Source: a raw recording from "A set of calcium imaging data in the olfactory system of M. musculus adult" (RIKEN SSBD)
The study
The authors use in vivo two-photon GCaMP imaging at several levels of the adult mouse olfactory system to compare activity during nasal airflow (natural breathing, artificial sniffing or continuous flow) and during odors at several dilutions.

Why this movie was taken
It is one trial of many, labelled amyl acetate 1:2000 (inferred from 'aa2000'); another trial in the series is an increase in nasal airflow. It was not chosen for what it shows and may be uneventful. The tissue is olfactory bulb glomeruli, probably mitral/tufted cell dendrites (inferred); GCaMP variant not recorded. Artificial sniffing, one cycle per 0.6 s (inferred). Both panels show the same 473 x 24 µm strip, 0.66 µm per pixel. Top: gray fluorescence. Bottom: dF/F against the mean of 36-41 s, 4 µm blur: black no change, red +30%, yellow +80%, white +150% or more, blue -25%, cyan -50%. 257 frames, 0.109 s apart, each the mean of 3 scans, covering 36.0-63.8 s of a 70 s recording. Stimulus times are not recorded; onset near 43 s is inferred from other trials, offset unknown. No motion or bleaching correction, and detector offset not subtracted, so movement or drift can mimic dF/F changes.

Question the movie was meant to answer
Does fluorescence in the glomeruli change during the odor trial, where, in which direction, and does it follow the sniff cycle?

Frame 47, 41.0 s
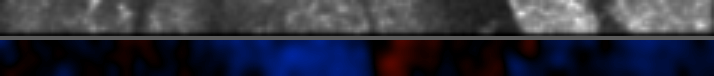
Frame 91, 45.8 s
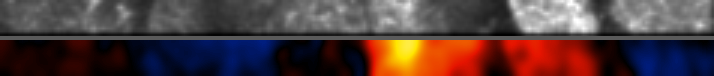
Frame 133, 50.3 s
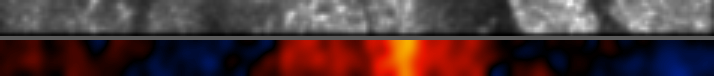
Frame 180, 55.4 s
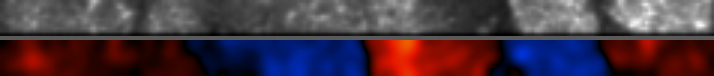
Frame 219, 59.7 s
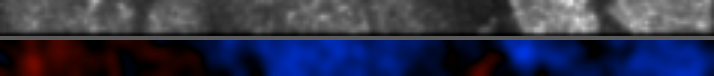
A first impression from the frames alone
Airflow and odor sensitivity combine differently in neighbouring glomeruli. Frames: before odor the central tufts and the dim neuropil on their left cycle at about 0.6 s, while the glomerulus just right of centre shows no consistent sniff rhythm. At 43.5-43.9 s the central and right-of-centre glomeruli rise strongly, and the dim left neuropil does not rise, with a sharp border at the central edge. The right-of-centre glomerulus is sniff-modulated only during odor. The companion airflow trial, as recorded in my earlier notes, gave roughly the reverse ranking. Inference: airflow responsiveness is not a fixed fraction of odor responsiveness and may depend on the receptor. It is also possible that amyl acetate is simply a poor ligand for the airflow-sensitive receptor.

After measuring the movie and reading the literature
Neighbouring smell-map units favour airflow or odor
In one mouse, seen in one trial of each kind, two neighbouring spots of the brain's smell map responded in opposite order to moving air and to a banana-like odor, while the spot between them responded strongly to both.

What cannot be tested comes first: there is one odor trial, one airflow trial and one animal, with no repeats, clean-air control, sensory-neuron recording or trial mixing airflow with odor. Cause and mechanism are therefore inferred.

What is seen is clear. Both movies show the same strip in register. At rest the central glomerulus and the dim neuropil on its left cycle with each sniff, by about 10.7% and 9.0%, in both movies. The tuft right of centre shows no reliable rhythm. Amyl acetate raises the centre by 113% and the right-of-centre tuft by 146%, while the dim neuropil stays within its resting range. More airflow raises the dim neuropil by 73%, the centre by 74% and the right-of-centre tuft by only 38%. The difference between the two flanking places leaves the range of all 92 comparison windows, in opposite directions in the two trials, and the order survives without normalisation. The active edge lies at x 262-285 for odor and x 215-230 for airflow (frames).

The count keeps the claim narrow. Of 7 territories, 2 rise with airflow but not odor, 1 strongly prefers odor, 2 respond to both and 2 to neither at onset. The reversal is one pair.

Several measurements go against the wider reading. Airflow and odor ranks are not shown to be independent (rho 0.32, or 0.54 unnormalised, neither significant). The far-left territory has a steady rhythm but little airflow rise. The right-of-centre tuft follows sniffs weakly in airflow, and dark gaps rise by about 20%. The dim neuropil dips by 8% during odor and recovers when it ends, so inhibition may act there. Phase gaps were too unstable between movies to use.

Processing could not have produced the reversal. Averaging three scans, a 4 um blur and a 24 um strip can soften edges and mix neighbours, and the strip may cut glomeruli, but both movies were treated alike. With 0.109 s sampling a faster rhythm could in principle alias to 1.67 Hz; the match to the inferred 0.6 s sniff makes that unlikely, and onset steps do not depend on it. Shifts were about a pixel or less.

The likely explanation is ordinary: separate airflow and odor drives, with amyl acetate a poor ligand for the dim region's receptor. The nearest paper opened reports a similar dissociation in rat units (PMC3027679). The probable source, unread, is said to report glomerulus-specific airflow oscillations and odor phase shifts. What remains new is one glomerular-scale example. The test that would matter is airflow gain against odor gain per glomerulus across the archive's repeats, odors and dilutions.

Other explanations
1. Movement or focus change. For: no motion correction; sniff-locked shifts of 0.03-0.12 px. Against: displacement sd at most 0.4 px, maximum 1.25 px, opposite patterns in aligned movies, quiet right-of-centre region at rest. No calcium-insensitive channel exists, and axial shift was not measured. Likelihood 0.03.

2. Odor traces carried by the air drive the 'airflow' glomeruli. For: clean air was not shown, and more flow would carry more odor. Against: nothing in the movies. Likelihood 0.25.

3. Lateral inhibition lowers dim-left activity during odor. For: from 45.8 s it sits about 8% low (-0.079 +/- 0.007), the rhythm falls from 9.0 to 6.0%, and it returns to 0 to +3% at 55.4-56.6 s, so drift alone does not explain it. Against: no early rise precedes the dip, which begins after the odor onset. Likelihood 0.35 for the later dip, 0.1 for hiding an onset response.

4. Dim left is out-of-focus light from the centre. For: similar rhythm, phases 6-9 degrees apart. Against: no odor rise while the centre rises by 113%; cycle means uncorrelated before stimulus (-0.21, -0.27; noisy, about 11 cycles). Likelihood 0.03.

5. Right-of-centre rhythm in odor is spill-over from the centre. Against: 17.9 against 13.8%, and 36 +/- 3 degrees apart. Likelihood 0.03.

6. Right-of-centre airflow rise is shared neuropil or spill-over. For: dark gaps rise by about 20% in dF/F. Likelihood 0.4 for part of it; if true, the reversal becomes larger.

7. Indicator threshold hides a resting airflow drive right of centre. For: weak locking with more airflow. Likelihood 0.25.

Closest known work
Nearest opened: PMC3027679 (passages read). Same: in rat mitral/tufted units, cells whose odor response changed with flow were not systematically those whose spontaneous activity changed with flow. Differs: rat, single units, isoamyl acetate among others, no neighbouring glomeruli in one field. What is left as new is only a mouse example at glomerular resolution, in 1 pair of territories.

PMC13116878 (passages read): same, uneven and partly airflow-driven basal activity between glomeruli. Differs: awake, slow ratio imaging, no airflow-odor pair.

PMC12506969 (passages read): mouse airflow discrimination, summarises the likely source. Differs: mainly behaviour and inhibitory neurons.

PMC7378796 (passages read): sniff-locking in OSN and bulb output neurons, variable among OSNs. Differs: no airflow gain against odor gain.

Not openable: PMC4299258 (Connelly 2015) and PMC6596515 (Wu 2017), leads known from citations only.

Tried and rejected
- Motion as the cause: rejected by in-plane registration; a synthetic 0.7/0.3 px shift was recovered as 0.72/0.30. A first registration script failed on a keyword.
- Detector offset or low baseline as the cause of the reversal: an assumed +/-0.05 offset and unnormalised gray both keep the order.
- Full reversal of the ranking: rejected (2 of 7 respond to both).
- Independence of airflow and odor ranks: not supported at n = 7; rho 0.17 from 8 regions in my first pass becomes 0.32, or 0.54 unnormalised, with 7 territories.
- 'Only during odor' rhythm right of centre: softened.
- Drift as the cause of the dim-left dip: weakened, since it ends with the odor.
- Phase gap as a finding: dropped.
- Cycle-mean correlations to define units at rest: too noisy with about 11 cycles; the right-of-centre parts give r 0.90 in one movie and 0.19 in the other.

